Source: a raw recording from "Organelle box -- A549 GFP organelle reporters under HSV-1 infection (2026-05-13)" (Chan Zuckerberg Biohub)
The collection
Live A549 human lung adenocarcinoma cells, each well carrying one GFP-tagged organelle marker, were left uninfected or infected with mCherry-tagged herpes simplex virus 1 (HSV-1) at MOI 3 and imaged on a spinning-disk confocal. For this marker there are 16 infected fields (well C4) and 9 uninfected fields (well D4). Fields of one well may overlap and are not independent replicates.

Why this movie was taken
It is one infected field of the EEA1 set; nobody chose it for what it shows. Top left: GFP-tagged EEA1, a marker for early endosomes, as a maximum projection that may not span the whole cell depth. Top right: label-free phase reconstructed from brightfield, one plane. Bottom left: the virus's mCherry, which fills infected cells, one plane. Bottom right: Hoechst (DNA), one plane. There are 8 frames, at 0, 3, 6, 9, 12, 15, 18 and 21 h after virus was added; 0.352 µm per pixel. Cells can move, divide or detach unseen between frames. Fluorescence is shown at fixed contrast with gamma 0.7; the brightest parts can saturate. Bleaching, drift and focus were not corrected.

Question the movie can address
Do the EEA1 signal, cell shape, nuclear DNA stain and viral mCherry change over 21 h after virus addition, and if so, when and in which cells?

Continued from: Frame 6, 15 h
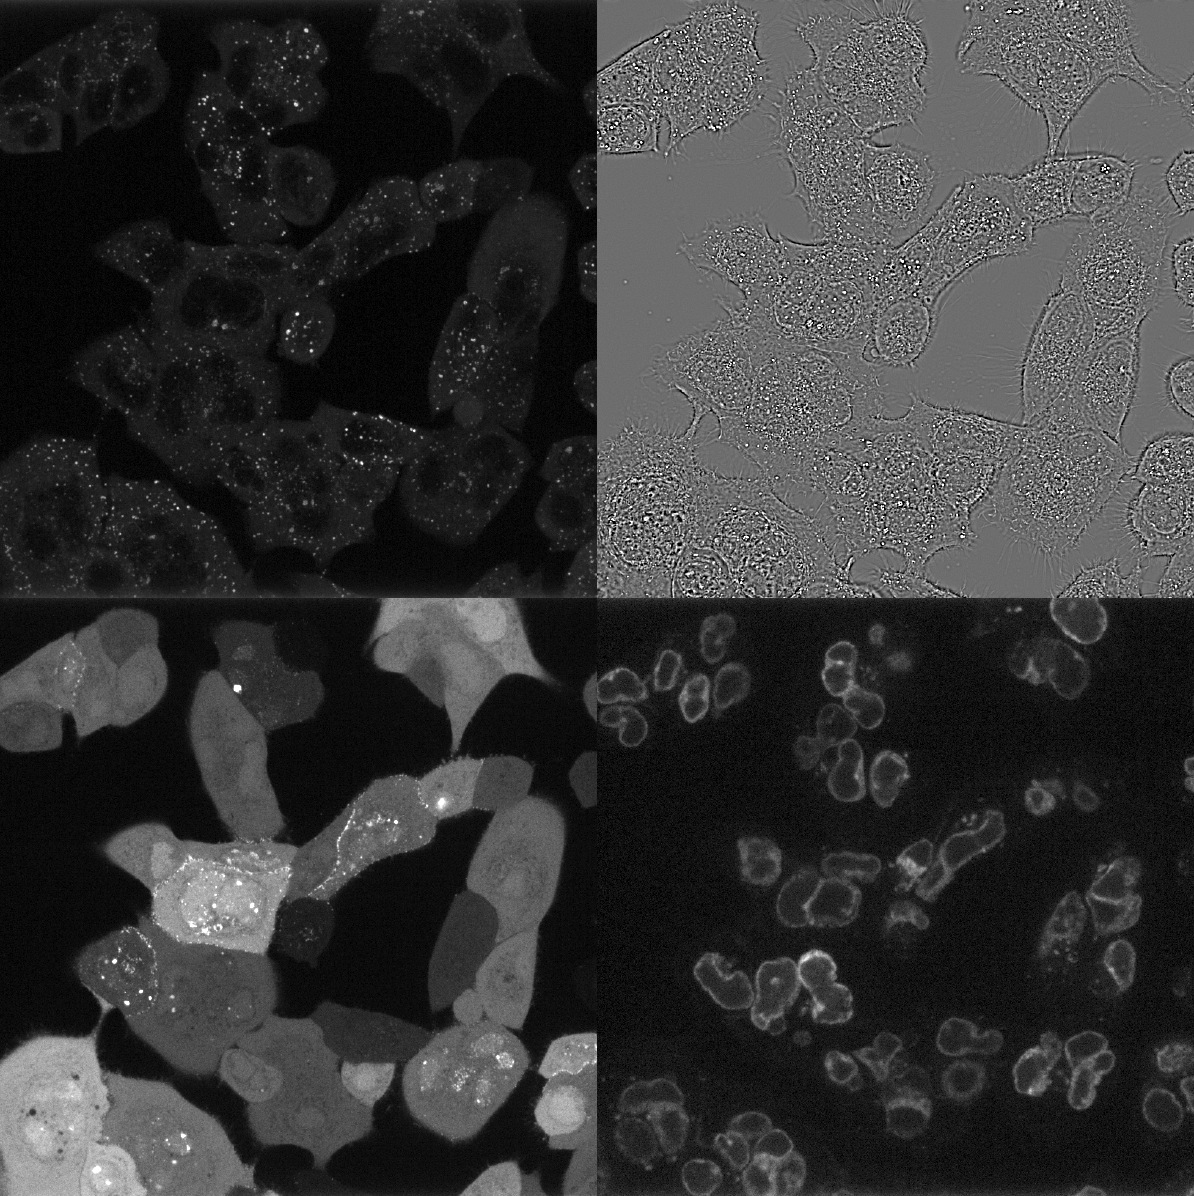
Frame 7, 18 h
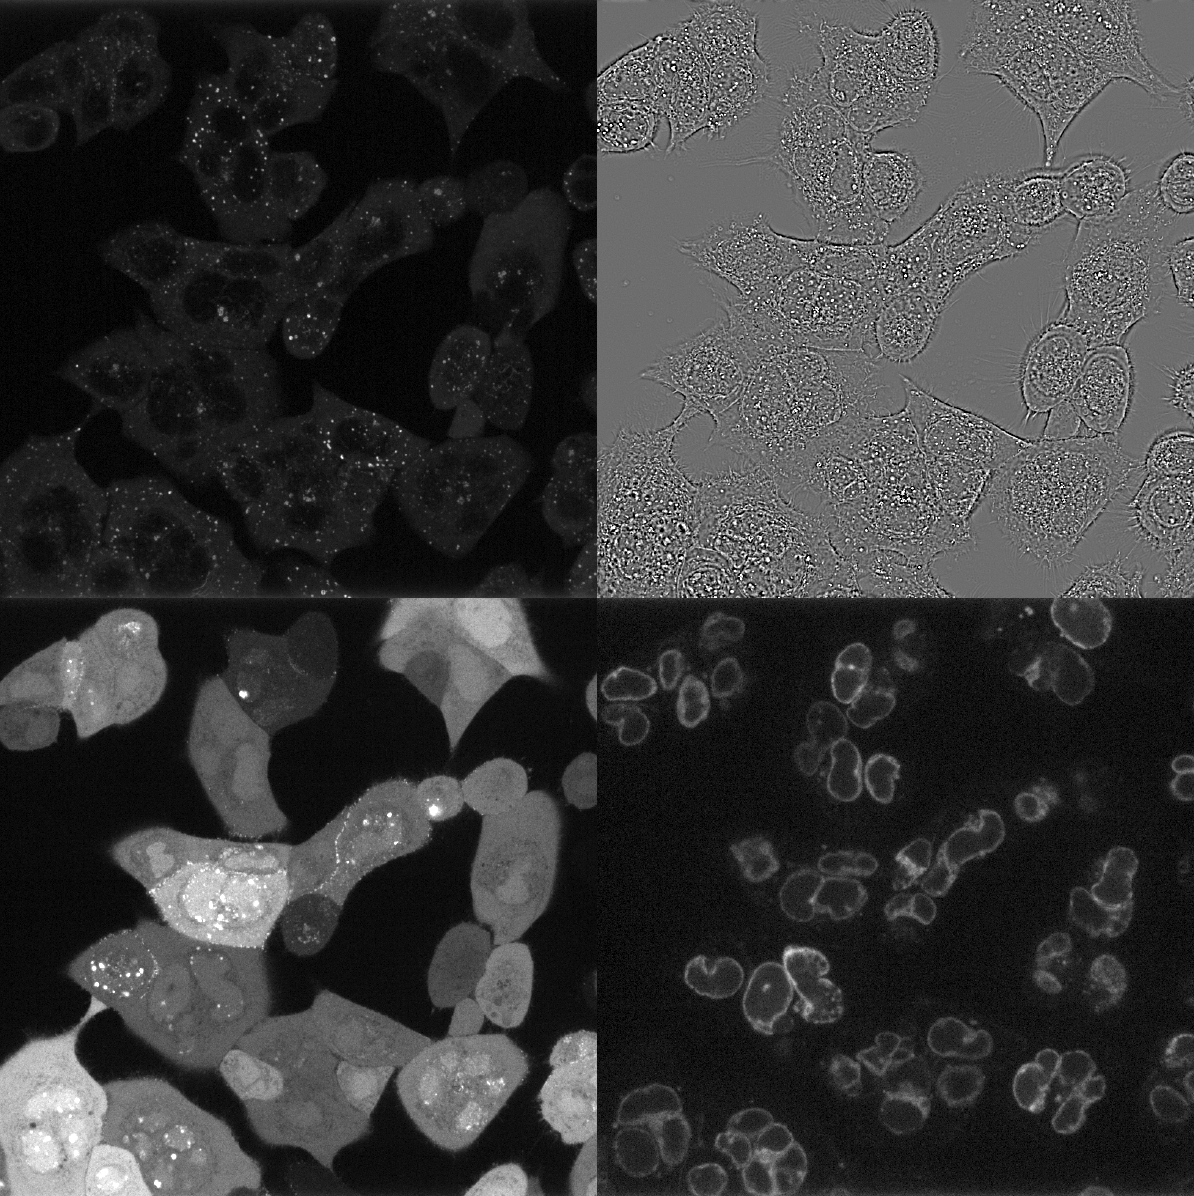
Cytopathic rounding now joins late viral expression, but only in some cells. In the tall right-hand group, the two lower cells have pulled in and rounded, leaving retraction fibres, and the pair at the end of the neighbouring chain has rounded too. Weakened adhesion and cytoskeletal remodelling are probable causes. One rounded cell is weakly mCherry-positive, so reporter level does not predict rounding; most cells stay spread.

The flat laggard below the central gap has tripled its mCherry and now slightly exceeds its neighbour, which also rose. Sharing contents through fusion could level the two but not lift the laggard above its neighbour, so delayed, rapid expression of its own is likelier. More nuclei stand out above their cytoplasm in mCherry, perhaps through nuclear accumulation of the tagged product or a thinner cytoplasm.

Scattered EEA1 puncta dim further, including in the elongated cell, but juxtanuclear clusters stand out. The tall group's upper cell keeps the one it had at 15 h, the elongated cell has a compact one, and the brightest binucleate cell keeps its own. Endosomes in these cells are therefore probably gathered inward as well as lost; direct overlap with assembly sites is not resolved. Hollow, rimmed nuclei persist.

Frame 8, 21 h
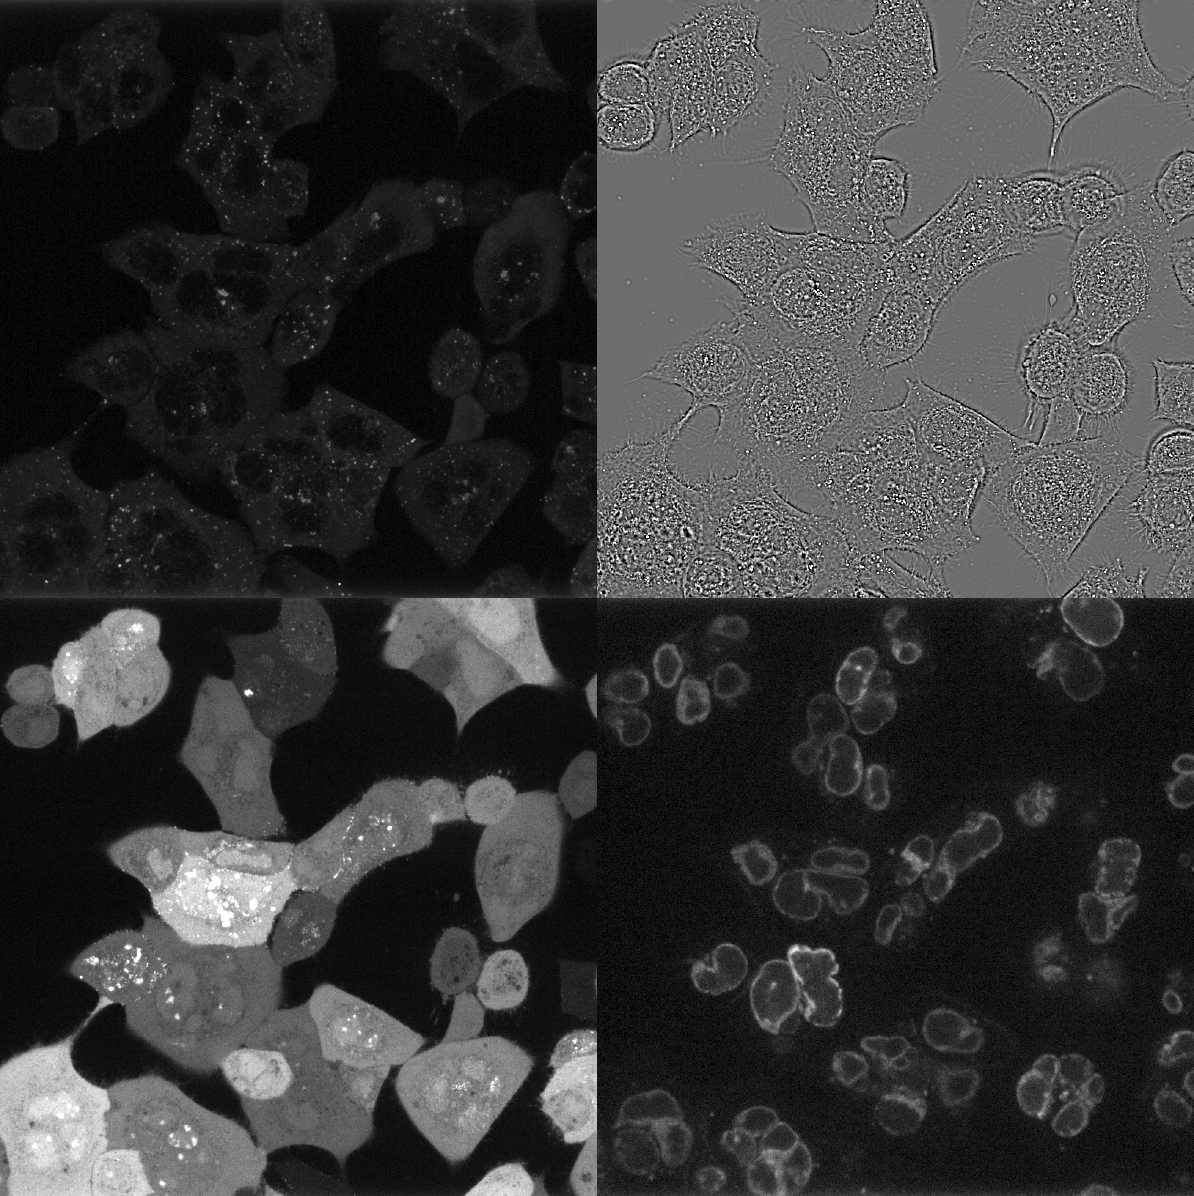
Infection is advancing into uneven late cytopathology, without wholesale cell loss. The rounded pair below the tall right-hand group has contracted further and stands on retraction fibres. Both cells show dark, mCherry-excluding inclusions, perhaps vacuoles, and their Hoechst signal has faded or blurred. That could mean chromatin breakdown, or nuclei lifted out of the single plane as the cells round. A second cell has rounded at the upper-left edge, whereas the small rounded laggard beside the elongated cell has flattened, so rounding is not always terminal.

mCherry bodies enlarge or merge around nuclei in the brightest cell and scatter more widely in the lower-left punctate cell, fitting continued assembly or aggregation. Below the central gap, one flat cell now clearly outshines its neighbour across a sharp border and has gained perinuclear puncta, further evidence against content exchange through fusion.

Detectable EEA1 puncta are down to about a sixth of their 0 h density, while uninfected fields keep theirs, so bleaching cannot be the main cause. Haze also falls in uninfected fields and is a poorer guide. The juxtanuclear EEA1 clusters in the tall group's upper cell, the elongated cell and the brightest binucleate cell persist, so inward redistribution was not a passing event there. Rimmed nuclei persist.

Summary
A549 cells sort incoming cargo through early endosomes, where EEA1 tethers vesicles before fusion. HSV-1 must enter, express its genes and replicate DNA in the nucleus. At 0 h the cells show scattered EEA1 puncta, textured nuclei and no mCherry. At 3 h one edge cell has a faint mCherry haze and a hollow nucleus. By 6 h a few cells express mCherry and the sheet has opened as cells retract. By 9 h most cells are positive at very different levels, probably reflecting varied delays after entry. Nuclei with a Hoechst rim and dark interior appear in several cells by 6 h and form the majority by 12 h, fitting replication compartments that displace host chromatin. mCherry puncta begin in one cell at 6 h and by 12–15 h gather around nuclei and along some contacts, consistent with virus assembly and delivery to junctions. EEA1 puncta fade unevenly from 6–9 h to about a sixth of their starting density by 21 h, while clusters beside nuclei persist in several cells. Some cells round at 18–21 h, but most stay attached, and sharp mCherry borders argue against widespread fusion.

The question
Yes, for all four features, with limits on cause. mCherry becomes clear in a few cells at 6 h and in most at 9 h, then generally rises to 21 h. Nuclear rims emerge at 3–12 h, including in weakly positive cells, and are rare in uninfected fields. Cells retract by 6 h, often before visible mCherry, and some round at 18–21 h irrespective of reporter level; in three uninfected fields the sheets instead spread and cells go on dividing. EEA1 puncta density falls in this and two other infected fields but stays near its 3 h level in those uninfected fields, so bleaching does not explain it. By contrast, EEA1 haze and Hoechst brightness also fall without virus and say little. The controls come from one other well and fields are not independent replicates, so well effects and exposure to the inoculum are not separated from infection. One projected EEA1 channel cannot tell lost endosomes from lost tether.

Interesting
1. Endosomes seem to be gathered inward as well as lost. In the tall group's upper cell, scattered puncta fall by about three-quarters between 12 and 15 h while its dimmer neighbour keeps its own, and a juxtanuclear cluster remains to 21 h; the elongated and brightest binucleate cells show clusters too. In infected fibroblasts, early endosomes collect at the juxtanuclear assembly compartment and later disperse [PMC7948757]; no dispersal was seen in these three cells. Moderate confidence; test with trans-Golgi, gC, PI3P and Rab5 markers and EEA1 blots.

2. mCherry distribution differs between cells: at 12 h one cell has bright puncta in dim cytoplasm, while others are bright and nearly uniform. Puncta could be assembly sites, aggregates or virus taken up from neighbours. The difference is clear, its cause uncertain; test with capsid and lysosome stains, electron microscopy and entry-blocking antibody added after infection.

3. Nuclear remodelling seems to run ahead of reporter build-up, since one cell with barely detectable mCherry at 3 h, and some weakly positive cells later, already have hollow nuclei. Genome replication may precede strong reporter expression. Moderate confidence, as irregular nuclei existed at 0 h; test with ICP8 staining, a viral polymerase inhibitor and faster tracking.

